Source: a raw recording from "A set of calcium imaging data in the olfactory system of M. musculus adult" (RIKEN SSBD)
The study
Two-photon GCaMP imaging in living adult mice, at successive stages of the olfactory system, compares activity during nasal airflow (natural breathing, artificial sniffing or continuous flow) and during odors at several dilutions.

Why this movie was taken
It is one of many odor trials. The mouse is tracheotomized, with artificial sniffing inferred at one cycle per 0.6 s. Mitral/tufted cells of the olfactory bulb, inferred to be dendrites in glomeruli, contain GCaMP3 (brighter when calcium rises). The odor, inferred from the label, is benzaldehyde 1:100 for 12 s; onset is not recorded and is inferred at about 55 s. Both panels show the same 509 x 24 µm strip, 0.66 µm per pixel. Top: fluorescence, gray. Bottom: dF/F against the 48-53 s mean, blurred by 4 µm: black no change, red to yellow to white increase, blue to cyan decrease. Each of 264 frames averages 3 scans, 0.106 s apart, 48.0 to 75.9 s of an 81 s recording. Motion and bleaching are uncorrected; no sniff trace is available.

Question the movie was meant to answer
Does fluorescence change along the strip around the odor exposure and, if so, where, when and in which direction?

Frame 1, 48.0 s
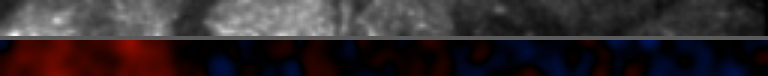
Mitral and tufted cells, the olfactory bulb's output neurons, are being watched here, probably through the dendritic tufts they send into glomeruli. Each glomerulus normally collects axons from sensory neurons expressing one odorant receptor. Their glutamate depolarizes the tufts, calcium enters and GCaMP3 brightens, while periglomerular and other interneurons inhibit or reshape the response. Sensory neurons in rodents can also respond to airflow itself, so sniffing alone may drive some glomeruli rhythmically. The experiment asks which of these tufts benzaldehyde excites or suppresses on top of that airflow drive.

The strip crosses several patches of finely textured neuropil, some roughly 60 to 110 µm wide and so of glomerular size, separated by darker gaps that probably hold unlabelled cells or vessels. Resting brightness differs between patches, but reflects GCaMP3 amount and focus as well as calcium.

About 7 s before the inferred odor onset, the neuropil at one end, perhaps two adjoining glomeruli, already sits moderately above its 48-53 s mean, while the rest shows only weak, patchy deviations. The rise stops near the dark gap, which suggests activity specific to those glomeruli, either sniff-driven or spontaneous. One frame cannot separate these from local tissue movement.

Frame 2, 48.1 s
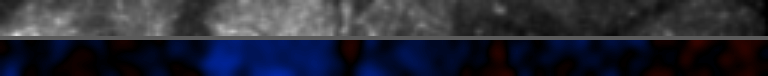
Calcium is falling in the tufts of all three brighter patches, from different starting levels. In about 0.1 s the neuropil at the elevated end lost nearly all of its rise, while the brightest glomerular patch, across the dark gap, went from near its mean to about 10% below it, and its neighbour dipped by about 5%. GCaMP3 usually takes a few tenths of a second to dim fully, because calcium must be cleared and then unbind, but each step here is only about a tenth of resting fluorescence, so a partial decay of this size is plausible.

The patches' fine texture keeps its pattern and place, and the narrow structure between the brightest glomerulus and its neighbour does not dim with its flanks. Sideways movement from heartbeat or breathing therefore does not explain the change, although a small shift in depth could still add to it. The end patches may be falling from an earlier sniff; a sniff-locked signal would have to recur about every 0.6 s. Before odor, this sets the flicker a benzaldehyde response must exceed and outlast.

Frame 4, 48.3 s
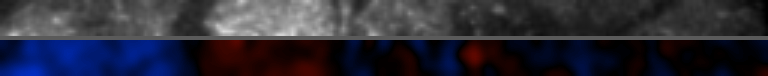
Neighbouring glomeruli now change in opposite directions, which fits sniff-driven input reaching their tufts at different phases of the cycle. At the end that started elevated, the neuropil keeps dimming, from near its mean to moderately below it. That makes about 0.3 s of continuous decline, plausible for calcium being cleared and GCaMP3 releasing it. Across the dark gap, the brightest glomerulus stays low for about another 0.1 s, then rises above its mean in a single step. Fast calcium entry could do this, since GCaMP3 brightens faster than it dims. Its neighbour recovers only to near its mean.

The rise fills that glomerulus and stops at its borders, while its texture stays in place, so sideways movement again does not explain it. A shift in depth could still brighten one patch while dimming another; repetition of this order about every 0.6 s would favour sniffing, unless the tissue moves with each sniff too. Benzaldehyde is not yet due.

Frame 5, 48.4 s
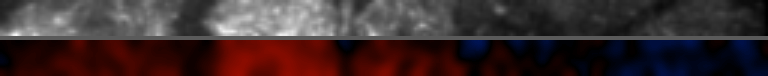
The tufts of three neighbouring patches are now brightening together, probably as one artificial sniff drives sensory input into their glomeruli. The end neuropil swings from moderately below its mean to slightly above it within about 0.1 s, while the brightest glomerulus, which turned upward one frame earlier, climbs further and its neighbour joins it. The opposite directions I noted at 48.3 s therefore look more like a short lag between glomeruli than opposed responses. Differences in airflow reaching their sensory neurons, or in local inhibition, could produce such a lag.

The texture brightens in place, including a bright spot in the end patch, and the dark gaps change little. The dim neuropil at the far end drifts weakly below its mean, so the whole strip is not brightening. Calcium entry fits this abrupt rise, but a focal shift could also reverse this fast. With the end patch high at 48.0 s and rising again now, a 0.6 s rhythm is possible but unproven.

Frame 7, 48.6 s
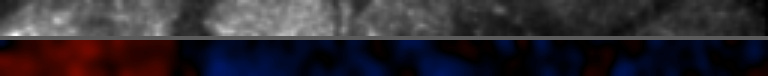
The glomeruli have now gone through roughly one sniff-length cycle, their tufts peaking in sequence rather than together as I wrote at 48.4 s. The brightest glomerulus and its neighbour were already near their peak then. In the next 0.1 s the brightest loses about half of its elevation and the neighbour a little, while the end neuropil climbs to its own peak at 48.5 s. By 48.6 s the end patch is falling but still moderately elevated, and the other two sit weakly below their means.

That arrangement resembles 48.0 s, about 0.6 s earlier, which supports sniff-driven input reaching these glomeruli with a lag of about 0.1 s. One cycle is not proof of a rhythm. The brightest glomerulus loses about a fifth of its resting fluorescence in 0.2 s, brisk for GCaMP3 but still a partial decay, and its texture stays fixed meanwhile, so only a depth shift remains as a movement explanation. The dim far-end neuropil stays weakly low, lowest as the end patch peaks, without a comparable peak of its own. Such cycling before odor would be the baseline on which benzaldehyde acts.

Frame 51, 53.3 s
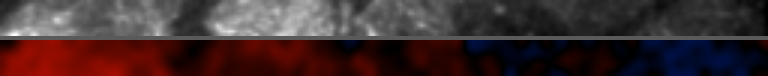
Benzaldehyde is not yet due, and the sniff-like cycle is still running at about 0.6 s without a lasting change. The tufts in all three brighter patches dim together, reaching a common low around 53.0 s. The brightest glomerulus and its neighbour then recover first and peak at 53.2 s, while the end neuropil stays low until 53.1 s and becomes clearly elevated only at 53.3 s. The same order, with about a 0.1 s lag, was present near 48.4 s, eight 0.6 s cycles earlier, which strengthens the case for airflow-driven input reaching these glomeruli at different phases.

The dim far-end neuropil cycles weakly the other way, by only about 3% around its mean: slightly raised at the common low and below its mean now. The ripple is even across that neuropil and its fine texture does not change with the cycle, so weak airflow input at a later phase, or inhibition by interneurons while the other glomeruli are active, could produce it; a small depth movement with each breath is not excluded. An odor response should now appear as a changed cycle or a shift that outlasts it.

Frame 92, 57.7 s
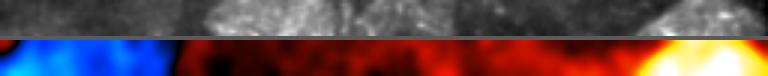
Benzaldehyde has probably reached the nose, and its first sniff excites every glomerulus in the strip before they diverge. Far-end tufts that were barely visible light up first, at about 55.1 s, as one sharply bounded glomerulus that nearly doubles within 0.2 s. By 55.2-55.4 s the opposite end is about 50% above its mean, a hidden glomerulus between the neighbour and the far end about 70%, the brightest glomerulus about 60% and its neighbour about 100%. Texture holds its place, so this is calcium; benzaldehyde probably drives many receptors here, at different latencies.

The opposite end then collapses. Its next airflow peak, due near 55.7 s, never comes, and by 57.7 s its tufts are about 20-35% below their mean and nearly textureless. Excitation first makes simple receptor block unlikely; strong inhibition recruited by that sniff, or sensory neurons driven until they stop firing, fits better. In other mice, such suppression survived GABA-B block but not glutamate-receptor block, as expected of inhibition within the bulb (PMC8578712).

The hidden glomerulus mostly fades after one sniff, leaving a weak rise that may include scattered light. The middle pair keeps pulsing, the neighbour's peaks falling from about 100% to 55% by 57.3 s. The excited far-end glomerulus stays high throughout, peaking roughly half a cycle away, near 57.0 and 57.7 s.

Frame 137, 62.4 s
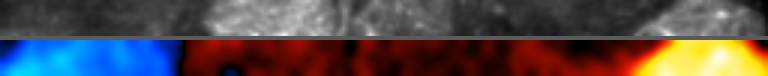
Benzaldehyde is now holding these glomeruli in a sustained pattern, about 7 s after its inferred onset. The excited tufts still cycle, peaking near 61.9 and 62.4 s and remaining well above their mean even at the 62.2 s trough. Either calcium does not clear between sniffs or some odor drive persists. Their peaks are modestly lower than at 57.7 s, suggesting partial adaptation in sensory neurons or growing inhibition; bleaching could contribute.

The middle pair sits near its mean around 62.0 s, rises abruptly and peaks at 62.2 s, roughly opposite in phase to the excited glomerulus. The brightest glomerulus has held its peaks near 40%, while its neighbour's have fallen from about 55% to 30% and no longer stay raised between sniffs, so the neighbour adapts much more. The weak rise between it and the excited glomerulus has shrunk to under 10%. The two members now peak together; before odor the neighbour trailed slightly, so benzaldehyde has shifted its timing as well as its size.

The suppressed end remains steadily low, slightly lower than at 57.7 s, with almost no sniff ripple. Tonic inhibition, or sensory neurons silenced after the first sniff, both fit; if inhibition arrives in pulses, calcium may already be too low to show them.

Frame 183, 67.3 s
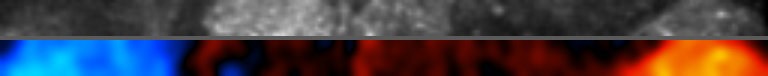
Benzaldehyde drive to the excited glomerulus has probably just begun to fail, close to its expected withdrawal at about 67 s. Its tufts still reached a high peak at 66.7 s, nearly matching 62.4 s, so there was little further adaptation over most of this interval. Calcium then fell until 67.1 s, and the next peak, due about 0.6 s after the last, is only a small rebound at 67.2-67.3 s. Losing most of a peak within one sniff fits declining odor better than gradual adaptation. The remaining elevation may reflect lingering odor, uncleared calcium or slow GCaMP3 unbinding.

The middle pair keeps its airflow-like cycle, so ventilation has not stopped: the brightest glomerulus peaks at 67.0 s, its neighbour about 0.1 s later, and both return near their means.

The suppressed tufts remain low, with almost no ripple, showing no recovery yet. Inhibition that outlasts the odor, or sensory neurons that have not regained their firing, could hold them down; the coming sniffs will show how long suppression outlives excitation.

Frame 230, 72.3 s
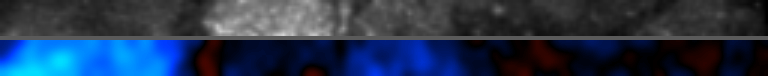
Benzaldehyde's excitation has ended, but suppression has outlived it and now extends into the middle pair. The excited tufts faded through shrinking sniff pulses, about 40% above their mean until 68.6 s and 10% at 70.4 s, then settled at the mean without undershoot. Lingering odor could sustain those pulses, since this glomerulus was also the first to respond.

The middle pair fell within a sniff or two of the odor failing. At 67.6 s the brightest glomerulus reached only its mean, and by 67.9 s it was about 20% down. Its peaks stayed below the mean until 70 s, while its neighbour sat about 16% low with almost no ripple. By 71.8-72.4 s the brightest again reaches its mean or slightly above, and the neighbour shows faint ripple. Airflow drive thus persists but is weakened, by adapted sensory neurons or by inhibition outlasting the odor; a drop this abrupt is not bleaching.

The opposite end remains as low as at 67.3 s, almost without ripple. Inhibition driven only by the excited glomerulus should have begun to fade, so that source looks less likely. Adapted sensory neurons or slow inhibition from other glomeruli remain possible.

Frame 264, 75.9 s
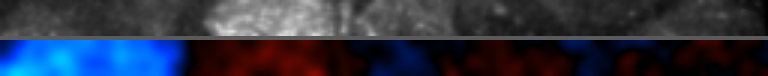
The middle pair's tufts are regaining their airflow response, and the suppressed end shows the first faint return of its own about 9 s after benzaldehyde's expected withdrawal. The brightest glomerulus jumps above its mean at 75.4 s, dips slightly below it at 75.7-75.8 s and rises again by 75.9 s, as sniff-paced calcium entry would. Its neighbour has regained its ripple, recovering to about its mean at 75.5 s, roughly 0.1 s later. This recovery argues against bleaching as the main cause of their earlier depression; weakened input or inhibition that has since faded fits better.

The end tufts remain about 30-37% below their mean, only slightly up on 72.3 s, but small rises now recur near 74.3, 74.9 and 75.5 s, about 0.1 s behind the brightest glomerulus as before odor. This ripple is only about a tenth of its former size, so airflow input is probably just beginning to drive them again. Sensory adaptation or slow inhibition specific to those glomeruli could explain the delay; in other mice, 30 s of odor weakened responses for minutes through sensory adaptation (PMC4585128).

The formerly excited glomerulus shows only a weak ripple, highest at the middle pair's trough, as before odor. Excitation therefore ended within seconds, while the deepest suppression outlasts this record.

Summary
Mitral and tufted tufts in several probable glomeruli receive sensory axons, so odor and airflow both shape their calcium. Before odor (48-55 s), three patches at one end and mid-strip cycled about every 0.6 s, with the end lagging by about 0.1 s, probably driven by sniffing. Texture stayed in place, so sideways movement does not explain the cycle; a small depth movement may add to it.

At about 55.1 s the far-end tufts lit up, and within a few tenths of a second every glomerulus in the strip was excited, including a previously hidden one that mostly faded after one sniff. The far-end glomerulus then pulsed with each sniff until about 67 s, somewhat lower after the first 3-4 s, and faded through shrinking pulses by about 70 s.

The opposite end reversed: from about 50% above its mean at 55.2-55.3 s it fell below it by about 55.7-56.0 s, nearly lost its ripple and was still about 30-37% below at 75.9 s, with only a faint ripple returning from about 74 s. The middle pair pulsed more strongly during odor, one member adapting from about 100% to 30%, dropped below its mean from about 67.8 s and largely recovered by 75.9 s. Neighbouring glomeruli thus turned one shared excitation into sustained, adapting or suppressed responses.

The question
Yes, and clearly for place, time and direction. The whole strip rises at about 55.1-55.4 s. The far-end glomerulus stays high and pulsing until about 67 s and is near baseline soon after 70 s. The opposite end rises for about half a second, then falls and stays low through 75.9 s. The middle pair rises with each sniff during odor and dips below its mean after it. Three repeat trials of the same odor in this strip show the same sequence, so it is not a single-trial accident; movement or bleaching would not readily produce it, since the changes are opposite and sharply bordered while texture stays in place.

The answer is partial for cause. Odor onset and sniffing were not recorded, there is no odor-free control, and full recovery of the suppressed end is not captured.

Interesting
1. The suppressed end was excited by the first odor sniff, then silenced before the next, and its suppression outlives the far-end excitation by at least 5 s. Excitation first argues against simple receptor block; strong inhibition, or sensory neurons that stop firing and then stay adapted, are likelier. I am confident of the timing but not the cause. Imaging calcium in sensory axon terminals would separate input loss from inhibition within the bulb; blocking GABA receptors locally would test the latter.

2. The excited glomerulus peaks roughly opposite in phase to the middle pair throughout the odor (about 0.27 s apart in a 0.6 s cycle), and the neighbour loses its slight lag behind the brightest glomerulus while odor is present. Sniff timing could therefore help distinguish odor from airflow input. I am fairly sure of the phases, which repeat across trials, but no sniff trace exists. Recording airflow, changing the sniff rate and using continuous flow would test it; under continuous flow the pulses should disappear.

3. The middle pair drops below its mean within a sniff or two of odor withdrawal and takes about 6-8 s to recover. This could be inhibition that outlasts the odor, or adapted sensory neurons responding less to airflow. The dip repeats across trials; its cause is open. Blank-odor trials, several concentrations and terminal imaging would show whether it scales with odor and where it arises.

